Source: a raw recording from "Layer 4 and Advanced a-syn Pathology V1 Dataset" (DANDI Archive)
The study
Alpha-synuclein preformed fibrils, which seed Lewy-like aggregates, were injected into mouse primary visual cortex (V1), and neuronal calcium was imaged there in vivo: layer 4 at 3-6 months after injection, and another mouse line at an advanced stage.

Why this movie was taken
It is one of many runs collected to follow V1 activity after injection. Live Scnn1a-Cre:GCaMP8s mouse 1845, 4 months after injection; the file does not say whether it received fibrils or was a control. The run is labelled DG, read as drifting gratings; stimulus times are not stored. Two-photon imaging of GCaMP8s, targeted mainly to layer 4 excitatory neurons; it brightens when they fire and does not label aggregates. Left: fluorescence. Right: rise above baseline (dF/F against each pixel's 30th percentile in this clip), black 0% to white +68%; fine speckle is noise, embossed edges are tissue motion. The clip is raw frames 393-992 of 1500 at 10 Hz, 4 averaged per frame (0.4 s), 0 to 59.6 s. Frames were rigidly aligned and smoothed; bleaching was not corrected. Scale not recorded; the view may be rotated or mirrored.

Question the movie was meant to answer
Which cells, if any, change in calcium signal during the visual stimulation run, when, and are changes isolated or shared across the field?

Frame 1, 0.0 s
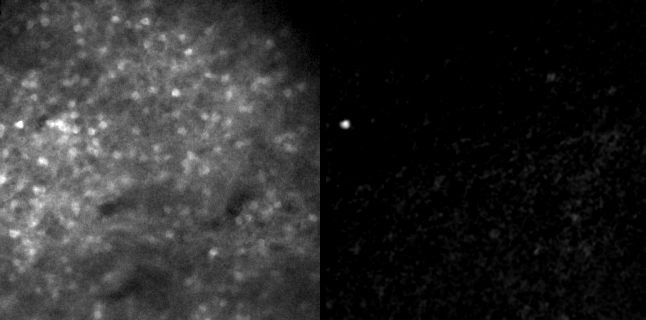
Layer 4 excitatory neurons of mouse primary visual cortex are the first major cortical stage for visual signals arriving from the thalamus, which they amplify through recurrent connections and pass mainly to layer 2/3. When one of these cells fires, voltage-gated channels admit calcium, which binds GCaMP8s and brightens the soma. In healthy V1, drifting gratings drive neurons according to the orientation and direction they prefer, so responses are usually sparse and differ between neighbours. The study asks whether seeded alpha-synuclein, which is concentrated at presynaptic terminals, alters this activity; this mouse's treatment is unknown, and aggregates are not visible here.

The population is mostly quiet now. Many round somata sit in a hazy background, probably out-of-focus cells and neuropil, and the dark elongated gaps are probably blood vessels. Resting brightness reflects indicator expression and focus as well as calcium, so bright cells are not necessarily firing. Only one soma, just beside the dense bright cluster, stands clearly above its own baseline, while that cluster does not rise with it. This cell has probably just fired a burst, begun before the clip opens. The faint mottling elsewhere is too weak to separate from noise, and without stimulus times this event cannot be called visually evoked.

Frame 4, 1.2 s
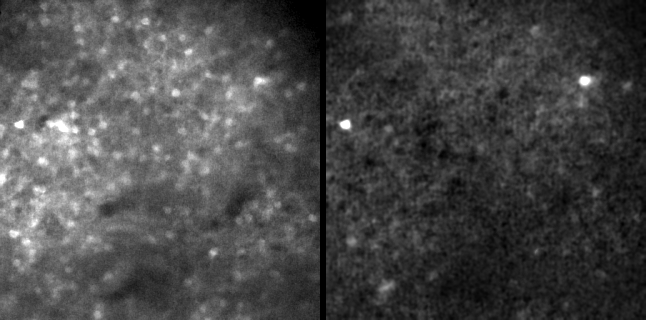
A second neuron has joined the first, while the surrounding network shows a weaker, more diffuse calcium rise. The first soma has stayed above baseline throughout. Its apparent gain since the start is not secure, because the tissue around it has lifted too and the cell sits near the display ceiling. GCaMP8s signals from brief firing usually fall within about a second, so this cell has probably kept spiking or fired again, rather than fading after the single burst I suggested earlier.

The second soma, across the field, was near baseline 0.4 s ago and is now near the top of the range. So fast a rise fits a burst of action potentials whose calcium entry outpaces clearance. Its neighbours have not risen comparably, as expected of sparsely tuned V1 cells.

The faint rise, strongest in the upper field, has built since 0.4 s until the tissue is about 18% brighter than at the start. It is probably neuropil, where axons and dendrites carry shared input; a loss of focus should have washed out the somata, which keep their contrast. Whether a grating drove either change remains unknown.

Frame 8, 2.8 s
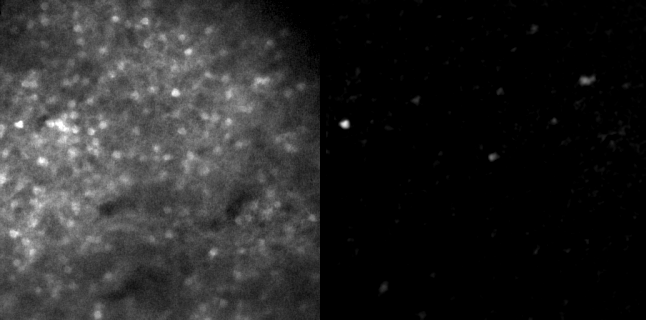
The shared calcium signal has now collapsed. It lasted through 2.0 s, fell at 2.4 s, first in the lower field, and by 2.8 s nearly all the tissue is at or below baseline. The same somata stay sharp, which again argues against a focus shift. More likely, many axons and dendrites lost a common drive together, either at the end of a grating or in a brief change of cortical state.

Individual neurons fired in turn during this decline. A soma in the upper field peaked at 2.0 s and then faded, while one near the centre began rising at 2.0 s, peaked at 2.4 s and is already falling, along with several weaker cells. Their staggered peaks suggest different inputs or tuning rather than one synchronous burst. The second soma is fading, as expected once calcium clearance exceeds entry. Only the first remains strongly elevated, probably through continued spiking.

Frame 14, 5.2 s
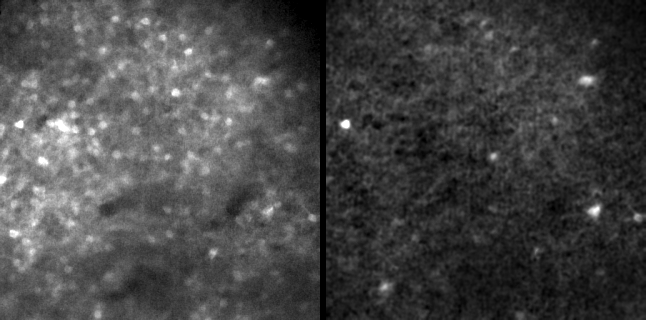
The network has gone through another shared calcium rise and fall, and a third is beginning. The background rises at 3.6 s, holds through 4.0 s, is down by 4.4 s and returns at 5.2 s. This recurrence suits a common drive that waxes and wanes better than the single loss of input I described earlier. Spacing of about 2.4 s and then 1.6 s does not establish a stimulus rhythm. The haze between cells gains far more than the bright somata do, which fits neuropil activity better than a change in illumination or detection.

Selective somata change on top of it. The second neuron, nearly faded at 3.2 s, peaks again at 3.6 to 4.0 s, so it has probably burst once more. A nearby cell, weakly elevated since 2.4 s, surges with it at 3.6 s and is nearly at baseline by 4.8 s. Now a neuron beside the dark, probable vessel gap has lit up within 0.4 s, with a weaker one near it. The first neuron dipped at 3.2 s, then recovered, suggesting renewed firing rather than unbroken spiking.

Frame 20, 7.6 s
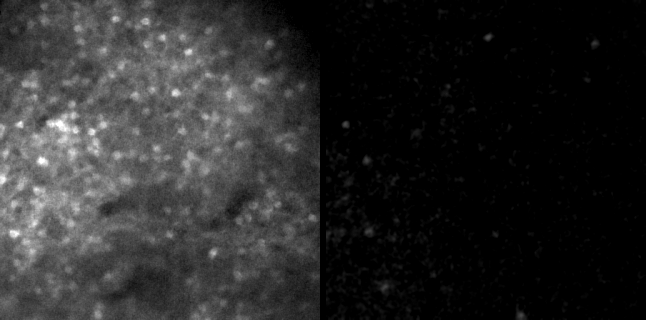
The network has gone quiet again, and the first neuron has finally ended its long activity. Its calcium stays high through 6.4 s, then falls to a faint trace by 7.6 s, as expected once spiking slows or stops and clearance takes over.

Before this lull, two separate upper-field neurons rise at 5.6 s, peak together at 6.0 s and are faint by 6.8 s. They may share an input or tuning, but one coincidence cannot show a connection. The neuron beside the probable vessel fades after 5.2 s, so its burst was brief.

The shared signal falls from 6.4 s, lingering longest around the first neuron's side of the field. This unevenness suits a local loss of neuropil activity better than uniform dimming, though slight tissue motion remains possible. The field-wide return at 7.2 s lasts one frame and briefly lifts the two fading upper somata, so I would not read that as new firing. Falling below baseline does not itself demonstrate inhibition.

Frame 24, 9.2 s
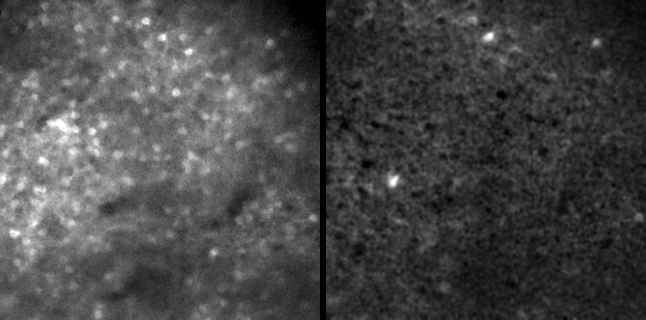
A few neurons have begun firing out of the lull, and they do not start together. A soma on the densely labelled side of the field, at baseline at 7.6 s, is faint at 8.0 to 8.4 s, clear by 8.8 s and near the top of the range at 9.2 s. This stepwise climb suggests spikes adding calcium faster than it is cleared. The two upper-field somata still faint at 7.6 s stay weak through 8.8 s, then brighten together, one strongly. That is compatible with shared input, but not proof of it.

The field-wide rise, begun at 8.8 s, leaves the tissue about 22% brighter at 9.2 s than at 8.4 s. Some somata blur slightly and some bright ones fall below their own baseline, so movement or a focus shift contributes and may exaggerate the upper pair's jump. Blur that slight would not readily lift the whole field, so neuropil activity is the better explanation for most of it. Broad rises have now come near 1.2, 5.2 and 9.2 s, with others between, which hints at a drive repeating about every 4 s.

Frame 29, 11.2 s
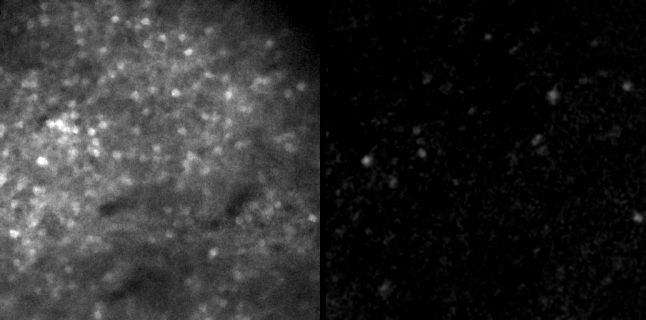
Firing has passed to a new set of neurons while the field-wide signal has dropped away. The soma that was climbing at 9.2 s holds through 9.6 s and then fades, and the upper pair weakens from 9.6 s, so all three bursts were probably brief. At 9.6 s the upper-field soma that fired at 2.0 s brightens again, with a central soma and an irregular patch to the right of centre. The patch later shrinks to a soma-sized spot, so its spread may have been active neuropil or motion.

The clearest event is a soma below the dense cluster that begins at 10.0 s and peaks at 10.4 s, just as the background collapses. Rising against that fall makes its calcium increase convincing. It then declines over 0.8 s, as expected when clearance exceeds entry.

One far-side neuron appears at 10.8 s and another nearby at 11.2 s, both modest. The background loses about 15% within 0.4 s. Somata stand out better only because the haze around them drops; their own contrast does not increase. This fits falling neuropil activity better than refocusing.

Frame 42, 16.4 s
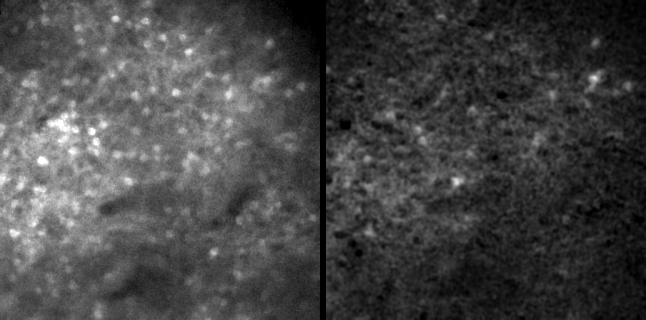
The second neuron, on the far side, fires again and gives the strongest burst of this interval. It is at baseline at 12.8 s, near the top of the range at 13.6 s and mostly faded by 14.8 s. It stands out in raw fluorescence too, far beyond the surrounding lift, so spike-driven calcium entry is the best reading. The signal is elongated and its centre slides sideways as it decays, so a touching neighbour probably fires as well. The brightening at 16.4 s sits on that neighbour rather than on the second neuron.

A bright soma below the dense cluster behaves differently: it sinks at 11.6 to 12.0 s, climbs from 12.4 s, stays strong to 14.8 s and is weak at 15.6 s. Its dip begins while the background is still low, which suggests a separate, renewed bout of spiking. A soma beside the elongated probable vessel is faint at 15.6 s and bright at 16.4 s, probably a new burst.

The field-wide rise at 16.4 s comes with slightly softened somata and dark, displaced-looking spots, so some movement may inflate the individual increases. The tissue nevertheless gains about 17% since 15.6 s, more than so small a blur should produce, so shared neuropil activity is likely too.

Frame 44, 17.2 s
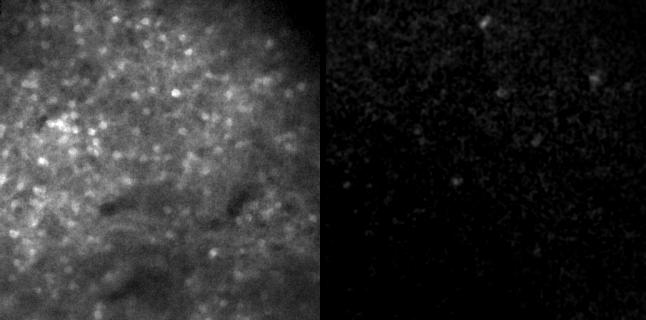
The shared signal falls away in two steps by 17.2 s, leaving only a few neurons above baseline. Somata stand out more as the haze drops but gain no real contrast of their own, so falling neuropil activity probably accounts for most of the loss, with recovery from slight tissue movement contributing. The lower field ends darkest.

Against this drop, the second neuron's far-side neighbour and the soma beside the probable vessel fade but remain distinct at both steps. That strengthens the case that both had fired at 16.4 s, and their decline fits calcium clearance once spiking slows, though the falling background exaggerates it. Weaker spots near the dense cluster mostly disappear with the background, so they are poor evidence of firing.

One upper-field soma emerges faintly at 16.8 s and is clear at 17.2 s, rising while its surroundings dim, so it has probably begun a modest burst. A bright upper-central soma also rises, but it was a dark spot at 16.4 s, so its return to focus is a plausible alternative.

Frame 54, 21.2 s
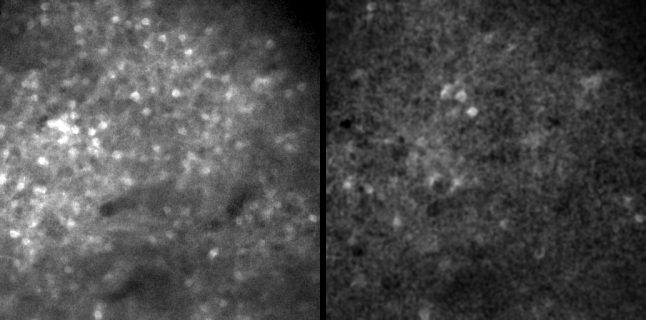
A scattered group of neurons fires, falls quiet, and is followed by a different, more compact group. By 18.0 s, somata in the upper field, on the far side and below the dense cluster are elevated. Several stay bright at 18.4 s although the background has dropped, so spike-driven calcium entry is more convincing than a field-wide artefact.

Near the dense cluster, activity is staggered: one soma is strongest at 18.0 s, another appears at 18.4 s, and a bright soma at the field's edge stays strong through 19.2 s. Most others have faded by then, so that cell probably spiked longer. Its trace outlasts the shared fall at 20.0 to 20.4 s, the deepest lull so far. Somata remain sharp then, so reduced neuropil activity or general dimming fits better than defocus.

By 21.2 s three neighbouring upper-central somata brighten, perhaps through shared input. Two also stand out in raw fluorescence, supporting firing, although they rise with the background. That broad rise is crisp, so neuropil activity explains it better than motion. Broad rises have now recurred near 1.2, 5.2, 9.2, 13.2, 17.6 and 21.2 s, about every 4 s with irregular ones between, as a regularly repeated stimulus could produce.

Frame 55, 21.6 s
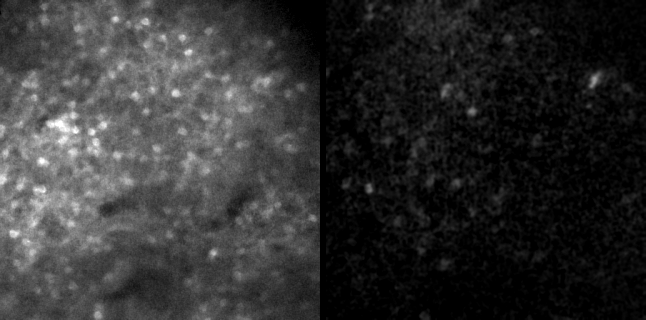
The shared signal collapses within 0.4 s, and the few neurons that stay above it are the best candidates for real firing. Somata were already sharp in the rise and gain nothing as it ends, so falling neuropil activity is the likeliest cause; the loss of the dark-centred spots leaves room for a small shift of tissue as well. A faint haze persists mainly in the upper field.

The upper-central trio now separates. The lowest soma remains distinct and the outer one is weaker but present, consistent with calcium still clearing after spikes. The middle one is almost at baseline, yet remains visible in raw fluorescence, so its raw brightness was weaker evidence of firing than I suggested.

On the far side, a diffuse patch sharpens into a brighter, elongated spot against the falling background. It lies on the second neuron's neighbour, which has probably begun a burst, although its shape leaves a touching cell or some local movement possible. A soma below the dense cluster also stays elevated.

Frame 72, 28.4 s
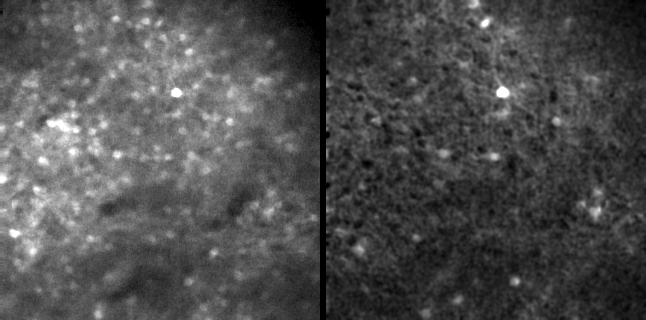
The network falls into a lull as deep as the one at 20.4 s, then one neuron emerges with the strongest burst of this interval. The far-side cell fades by 22.8 s. At 23.2 to 23.6 s almost every cell and its surroundings lie below baseline while somata stay sharp, so defocus is unlikely. Falling neuropil activity could contribute, but so uniform a drop also suits dimmer illumination or detection. A second, shallower dip follows at 24.8 s.

Scattered somata then rise with a broad signal at 25.2 to 25.6 s. Among them is the first neuron, beside the dense cluster, quiet since about 8 s. It stays bright at 26.4 to 26.8 s, when the background has collapsed again, so its renewed firing is convincing; it is gone by 28.4 s. A central soma dims in that dip and returns, suggesting repeated spiking.

An upper-central neuron, briefly faint at 22.8 s, brightens at 27.2 s and reaches the top of the range at 28.4 s, conspicuously in raw fluorescence too. Calcium is probably accumulating over repeated spikes. A faint line beside it, visible in raw fluorescence as well, may be a dendrite carrying back-propagating spikes.

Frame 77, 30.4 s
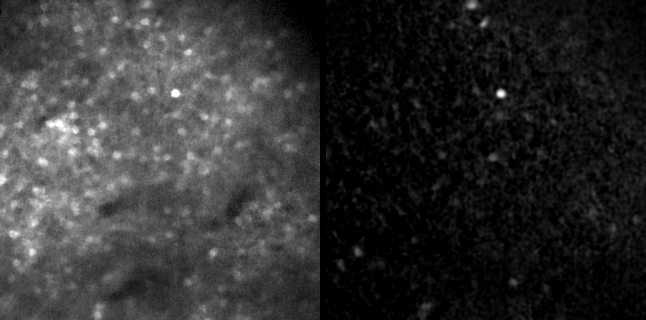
The network drops back into a lull while the upper-central neuron outlasts almost every other cell. Its soma stays at the top of the displayed range through 30.0 s, long enough that repeated spiking is likelier than one brief burst. It then shrinks and dims by 30.4 s, as expected when clearance overtakes calcium entry. The fine lines now radiate from this soma in several directions at 28.8 s and are lost by 29.2 s. One is plain in raw fluorescence at both 28.4 and 28.8 s, which strengthens the dendrite reading, although a small tissue shift at 28.8 s may have brought the processes into view.

A neuron to its right brightens at 28.8 s, holds through 29.2 s as the background falls, and is nearly gone by 30.0 s, so a short burst is convincing. The upper-field soma first seen at 17.2 s is also strong through 29.6 s and still fading at 30.4 s. Two central somata fade over the same period, probably clearing calcium too.

The background lifts once more at 29.6 s without reviving most of these cells, then falls over the next 0.8 s. With somata still fairly sharp, changing neuropil activity is likely; it is poor evidence of shared somatic firing.

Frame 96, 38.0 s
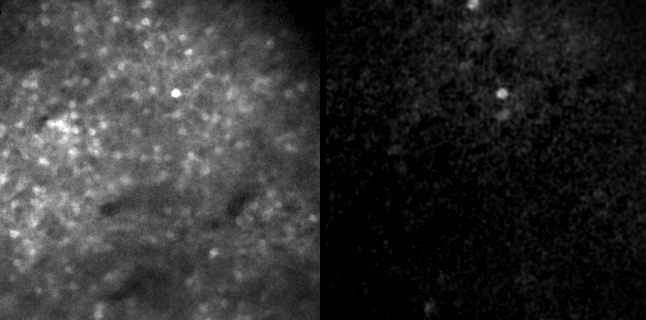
The upper-central neuron fires for several more seconds, goes silent and then fires again, while other cells take turns during its pause. Its soma is brighter at 31.6 s than at 30.4 s and still strong at 33.6 s, so I was wrong to read its dimming as the end of the burst; spiking probably resumed. It is weak by 34.4 s, near baseline at 35.6 to 37.6 s and bright again at 38.0 s with a fainter neighbour. An upper-edge soma also fades and returns by 38.0 s, perhaps through shared input or a repeated stimulus, though one recurrence cannot show either.

A neuron below the dense cluster is strong from 31.6 to 33.6 s, then fades. The first neuron, beside the cluster, fires again from 33.6 s, and one at the lower edge is bright by 34.4 s. The first stays distinct at 35.6 s, when nearly the whole field falls below baseline, making its firing convincing. Somata remain sharp then, so dimmer illumination or less neuropil activity fits that drop better than defocus.

At 36.0 s the shared signal jumps by about 28% within 0.4 s. The first neuron peaks with it and is faint by 37.2 s.

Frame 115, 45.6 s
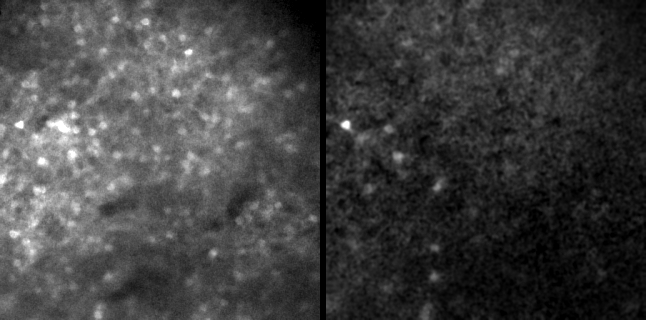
Activity passes from the upper-central neuron to cells around the dense cluster. The upper-central soma is brighter at 39.2 s than at 38.0 s even as nearly the whole field drops below baseline, so renewed spiking is convincing; it is weaker at 40.4 s and low by 41.6 s. The upper-edge soma has almost gone by 39.2 s, so their diverging time courses weaken the shared input I suggested.

The neuron below the dense cluster that fired at 31.6 s returns at 38.4 s, is strong from 40.4 to 42.0 s and fades by 44.4 s. The first neuron, silent at 40.4 s, is bright at 41.6 s, survives the shared fall at 43.2 s and is strongest at 45.6 s, probably through repeated spiking. A cell near it, also bright at 41.6 s, is gone by 43.2 s, so neighbours do not fire as a unit. An upper-field neuron flashes at 42.0 s and is nearly gone 0.4 s later, a brief burst.

Several somata below the cluster rise modestly at 45.6 s with the background; they remain crisp, so firing is plausible. The shared lift at 44.4 s spares the upper far side, which fits local neuropil activity better than uniform illumination.

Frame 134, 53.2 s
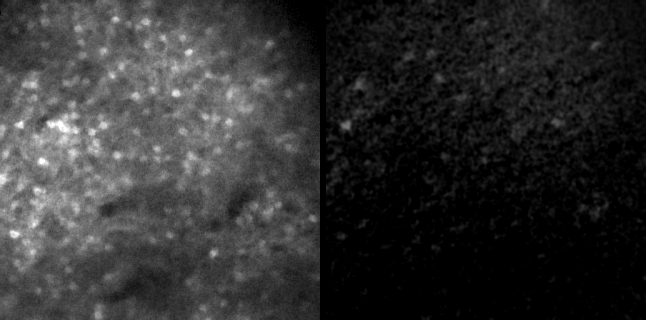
Brief bursts pass between separate cells, and the field then sinks into another lull. Two nearby central somata, below the upper field, are both near the top of the range at 48.0 s. One was moderately elevated at 46.8 s and at the ceiling from 47.2 s, while the other rose only at 48.0 s; both are weak or gone by 49.6 s. They may share some input, but their starts differ by about a second. Both stand out in raw fluorescence, which supports firing. A lower-field soma, already bright at 46.0 to 46.4 s before the strongest motion at 46.8 s, has also probably burst.

The upper far-side neuron that fired at 6.0 s gives the clearest time course: faint at 49.6 s, bright at 50.8 s, fading at 52.0 s and barely visible at 53.2 s, as calcium clearance overtakes entry. A soma below the dense cluster also peaks at 50.8 s, but has mostly faded by 52.0 s.

The first neuron fades from 46.4 s, is silent at 47.6 to 48.8 s, partly in sharp frames, and weakly fires again at 49.2 to 50.0 s and at 53.2 s, so its pause is real. The lull is deepest at 51.6 s; at 53.2 s the lower field dims most, which suits uneven neuropil activity.

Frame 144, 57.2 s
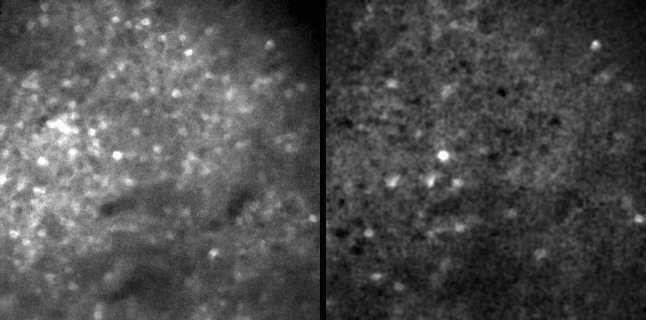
Firing passes from the first neuron to a central neuron, which sustains the strongest activity of this interval. The first neuron, beside the dense cluster, is faint at 53.2 s, near the top of the range at 53.6 to 54.4 s, then fades and is almost gone by 56.0 s. A far-side pair and a lower-field cell, bright at 54.0 s, are already weaker at 54.4 s, so their bursts were probably shorter. The brighter of the pair lies at the second neuron's position.

The central soma, the later-starting of the two at 48.0 s, is faint at 54.8 s and at the top of the range by 55.2 s, conspicuously in raw fluorescence too. It stays bright at 56.0 s, when almost everything else is below baseline, dims slightly at 56.4 s and is strong again at 57.2 s, probably through repeated spiking.

Two somata just below it emerge by 56.0 s in that same lull, and a third by 56.4 s, so some shared local input is plausible. All three strengthen by 57.2 s beyond the lift of the tissue around them, and cells remain crisp, so this is probably firing, although dark spots show that some motion continues.

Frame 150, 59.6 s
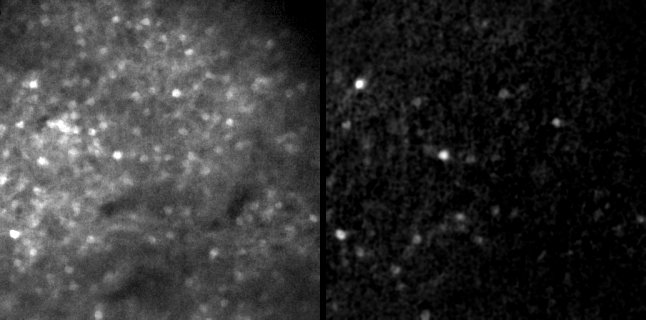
A new, widely scattered set of neurons fires as the trio below the central soma falls silent. The trio does not fade as a unit: two members weaken from 57.6 s, while the one nearest the probable vessel peaks at 58.0 s. All are gone by 58.8 s, even though the background lifts then, so calcium clearance is likelier than a shared dimming. The central soma fades to 58.4 s but recovers by 59.2 s and stays bright at 59.6 s as the field collapses, which suggests renewed spiking.

At 58.8 s, the first neuron near the dense cluster and cells at the lower edge and on the far side brighten within 0.4 s of each other. A common input could recruit them, but somata blur and embossed edges show tissue motion, which may exaggerate their synchrony. Their courses then diverge: the lower-edge cell persists while the others weaken. An upper soma beyond the cluster rises at 58.8 s and surges at 59.2 s, and its survival in the final fall makes firing convincing.

Over this clip, the secure activity is sparse and staggered, and several cells fire in repeated bouts. The shared signal keeps a rhythm of about 4 s, as a repeated stimulus could produce, but visual drive of any one cell and any effect of alpha-synuclein remain undetermined.

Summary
Layer 4 excitatory neurons receive thalamic visual input and pass it mainly to layer 2/3. When they spike, calcium enters the soma and GCaMP8s brightens, then dims as calcium is cleared. In this field, only a few neurons at a time rose clearly above baseline, and several fired in repeated bouts. The first neuron, beside the dense cluster, was active from 0.0 to about 7 s, fell quiet, and returned at about 25 to 27, 34 to 36, 42 to 46, 49 to 50, 54 to 55 and 59 s. A far-side neuron burst at 1.2, 3.6 and 13.6 s, with a touching neighbour active later. An upper-central neuron was active from 27.2 to about 34 s and again from 38.0 to about 42 s. A central neuron fired at 48.0 s, turned on again at 55.2 s and was still bright at 59.6 s. Weaker rises repeatedly swept much of the tissue, with the deepest lulls at 20.4 and 23.6 s. Most of these rises probably reflect neuropil activity, because the haze brightened by about a quarter while somata kept their contrast; tissue movement added clear blur at 46.8 and 58.8 s. Dimming of illumination remains possible in the deepest lulls.

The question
The movie answers this partly. It shows which cells change and when: individual somata scattered through the field brighten at staggered times. The firmest cases rise or persist as the background falls, as at 10.4, 26.4, 39.2, 56.0 and 59.6 s. Small groups sometimes overlap, as at 21.2, 48.0 and 58.8 s, but their courses usually diverge. The field-wide changes are shared and partly rhythmic. In 14 of 15 successive 4 s windows the tissue was brighter 1.2 to 2.0 s into the window than in the rest of it. About half of the abrupt somatic rises fell in that same 30% of the cycle. The 4 s period also appears in two other runs from this mouse and in runs from two of three other mice, so it probably follows the stimulus sequence. Without stimulus times this remains an inference, and no single cell can be assigned to a grating; without the treatment, nothing can be tied to alpha-synuclein. Cells active throughout could also be missed, because the baseline comes from this clip.

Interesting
First, the same neurons returned after silences of several seconds. The first neuron restarted at about 25, 34, 42 and 49 s, roughly every 8 s for part of the clip. This could reflect tuning to successive gratings, behavioural state or abnormal excitability. I am confident of repeated activity, but not of its cause. Aligning many trials to stimulus times, with blank periods, and comparing fibril and control mice would help.

Second, fine lines radiated from the upper-central soma at 28.8 s and were gone by 29.2 s; one was plain in raw fluorescence at 28.4 and 28.8 s. They are probably dendrites filled with calcium by back-propagating spikes. Confidence is moderate, because a small tissue shift may have brought them into view. Faster, higher-magnification imaging with a calcium-insensitive structural marker would test this.

Third, the shared signal kept its rhythm yet was often uneven, with the upper far side spared at 44.4 s. In layer 2/3 of mouse V1, neuropil responds to drifting gratings more reliably than neighbouring somata (PMC5519560), so a similar response here would fit. Irregular extra rises could reflect running or arousal. I am confident of the rhythm and the unevenness, less of their source. Recording stimulus times, locomotion and pupil size, with a static reference fluorophore, would test this.

